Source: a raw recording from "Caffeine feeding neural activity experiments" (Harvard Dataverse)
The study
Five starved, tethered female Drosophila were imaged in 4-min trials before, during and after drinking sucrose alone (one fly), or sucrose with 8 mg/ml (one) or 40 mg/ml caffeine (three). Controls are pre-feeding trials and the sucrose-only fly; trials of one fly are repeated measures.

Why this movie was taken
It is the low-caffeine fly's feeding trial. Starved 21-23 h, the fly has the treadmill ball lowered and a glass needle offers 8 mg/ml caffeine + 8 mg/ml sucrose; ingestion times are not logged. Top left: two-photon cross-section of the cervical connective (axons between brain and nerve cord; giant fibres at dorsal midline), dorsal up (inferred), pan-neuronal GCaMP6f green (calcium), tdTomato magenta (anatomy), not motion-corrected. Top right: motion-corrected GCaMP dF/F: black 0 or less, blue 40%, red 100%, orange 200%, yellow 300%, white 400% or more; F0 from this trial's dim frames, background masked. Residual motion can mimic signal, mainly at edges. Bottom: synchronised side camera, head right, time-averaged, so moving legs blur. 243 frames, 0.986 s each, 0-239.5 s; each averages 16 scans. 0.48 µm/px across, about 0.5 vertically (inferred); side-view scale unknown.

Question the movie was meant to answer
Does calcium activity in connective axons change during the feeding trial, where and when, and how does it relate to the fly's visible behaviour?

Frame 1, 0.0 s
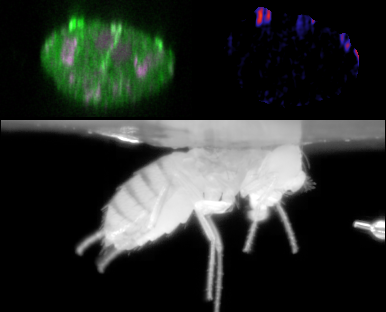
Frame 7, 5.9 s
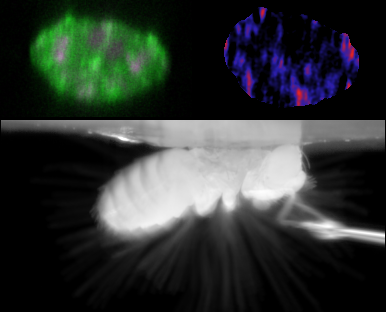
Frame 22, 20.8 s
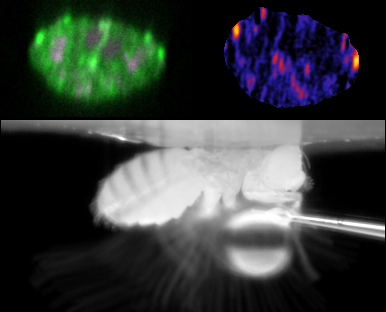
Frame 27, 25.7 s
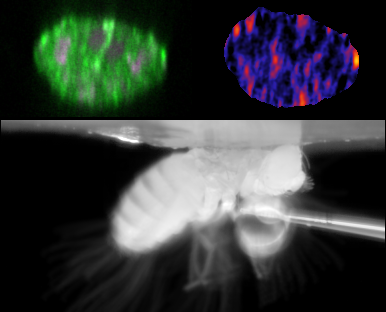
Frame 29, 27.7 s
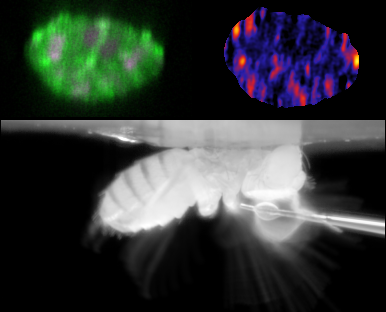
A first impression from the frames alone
Which dorsolateral group flares at rest changes during the trial. Frames: a more medial cluster flares in lulls at 0.0, 50.5 and 67.3-68.3 s, the last with a partner on the other flank. From 101.9 s the more lateral-lying group flares in stillness instead (101.9, 105.9, 136.6-139.5, 144.5-145.5 s), and the medial one stays near baseline in the flares examined. Many still seconds have no flare, so rest alone is not the signal. Inference: the two could report different covert acts or states. The change could follow tasting, intake, posture or elapsed time. Few events, so chance is possible.

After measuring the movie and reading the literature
Two neighbouring axons: together early, one alone later
In one fly's neck, two neighbouring spots of nerve-fibre activity flared together in three early still moments and one of them flared without the other in later still moments; the later spot was probably part of the early flares too, and the cause is untested.

Tests this finding needs but which could not be run: cell identity, this fly before feeding, full-rate video of the mouth, and the same axons in other flies. The cause is therefore untested.

The first reader saw one dorsolateral cluster flare in early lulls and a more lateral one in later lulls. The flares are real, but they are described differently once the raw images are aligned on the red anatomical channel. Two spots, 4 µm apart, account for most of them. In 3 of 3 strong early still flares (frames 1-2, 52-53, 69-73) both spots flare; in 0 of 4 strong later ones does the medial spot join. The order has p 0.029 at these thresholds and 0.008-0.143 over six choices, all made after seeing the data. With looser thresholds there are exceptions: solo events at frames 45 and 65 and a joint one around 101-115.

So the lateral axon probably did not take over: it was already the outer half of the early cluster, since a medial-only template fits early patches poorly (10-36%). Identity is inferred, at about 65%. The early lateral spot lies 1.5-3 pixels further medially, and a third, middle spot improves the fit at frames 69-70. In favour, it slides to the later position within frames 69-74.

Could processing have made it? The authors' dF/F panel displaces the lateral spot by about 5-6 pixels between early and late flares, which helps create the impression of two groups. One-second averaging, green saturation at frame 69 and a 0.09-0.35 rise in the red channel at the spots limit precision, but do not explain a green rise of about 0.5-1.3.

The signals differ. The medial spot follows the opposite flank beyond global activity (0.66), the lateral does not (-0.17). The medial spot's link to leg movement (0.49) is mostly shared global activity (0.10 after removal). The lateral spot is not a rest signal: it is bright in frames 225-242 while the legs thrash.

In the same fly 25 minutes later, joint bursts come first again, lateral-dominant periods follow, and joint bursts return. This speaks against a lasting change. Some medial bursts coincide with proboscis extension, but only 5 of 28 bouts do so strongly, scored unblinded.

The pair was matched in 1 fly only; 3 others were uninformative. The nearest paper opened, PMC10076225, already establishes connective axons tuned to rest or proboscis extension. Only this pair's description is left as new.

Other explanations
Identity (exclusive of the main 65%):
1. The early lateral spot is a different axon, 1-1.5 µm more medial, so one set does replace another: about 25%. For: early offset of 1.5-3 px and the gain from a middle template at 69-70. Against: continuous slide to A's position within frames 69-74, and A alone also drifting to 63.5. A third axon that merely adds to A in the brightest flares is compatible with the main reading.
2. Registration, edge or bleed-through artefact creates the flares: under 5%. For: tdTomato at the spots rises 0.09-0.35 in the early events and green correlates with it at 0.35-0.37. Against: the green rise is 2-8 times larger, the neighbour is flat, and the spots are visible in raw frames.
3. Something else: about 5%.

Cause of the joint-to-solo order (not exclusive of the above, all untested):
4. Chance: about 35%. Order p is 0.008-0.143 by threshold, chosen after seeing the data, with 3 joint events.
5. Proboscis acts evoke C bursts: 25%. For: proboscis out at main frames 1-5 and at other4 frames 6, 22-23, 32, 157; onset-triggered C at lag 0 exceeds all 233 circular shifts. Against: only 5 of 28 bouts have C>0.6; mean C in proboscis-out frames is not raised (0.24 vs 0.20, p 0.23); extensions at frames 40-84 show little C; scoring was unblinded; droplet and needle hide the mouth in the main movie.
6. Elapsed time in the trial: 20%. Both of 2 trials start with joint bursts, but they return late in the second.
7. Feeding or caffeine: under 10%. No unfed trial of this fly; the early joint pattern recurs in the later trial.

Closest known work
PMC10076225 (Chen et al. 2023; nearest; opened, passages): ascending axons in the connective that encode rest, walking, grooming or proboscis extension; one class ramps over trains of extensions. Same: connective axons with different state-dependent signals, some active at rest. Different: genetically identified cells and many flies; here pan-neuronal, identity and direction unknown, one fly.
PMC9605690 (descending populations; opened, passages): descending axons in the same cross-section mostly encode walking, fewer grooming or rest. Same: mixed tuning. Different: brain-restricted labelling and no feeding.
PMC9411199 (source; opened, passages): global and regional activity only in what I read.
PMC6197219 (search abstract only): the imaging method.
Left as new: only the description of this one pair in two trials of one fly.

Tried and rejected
Proboscis trigger for A: frames with the proboscis out have A 0.40 against 0.30 (circular p 0.03, uncorrected, unblinded), too weak to claim. A as a rest axon: rejected by frames 225-242 during leg thrashing and by rho 0.06 with ball sharpness, used as a stillness measure, in other4. C as a specific movement axon: its leg-blur correlation drops from 0.49 to 0.10 after removing global activity. Focus drift as the reason C vanishes: unlikely, since tdTomato correlation stays at 0.98-0.997 and C returns during movement. Midline spot at dF/F x=294 as partner of A: rho 0.25, and it sits on the outline edge. Side-video correlation maps: diffuse, maximum 0.44 and 0.36. A middle template was not needed in frames 73-139 (weight 0) but improved 52-53 and 69-71.

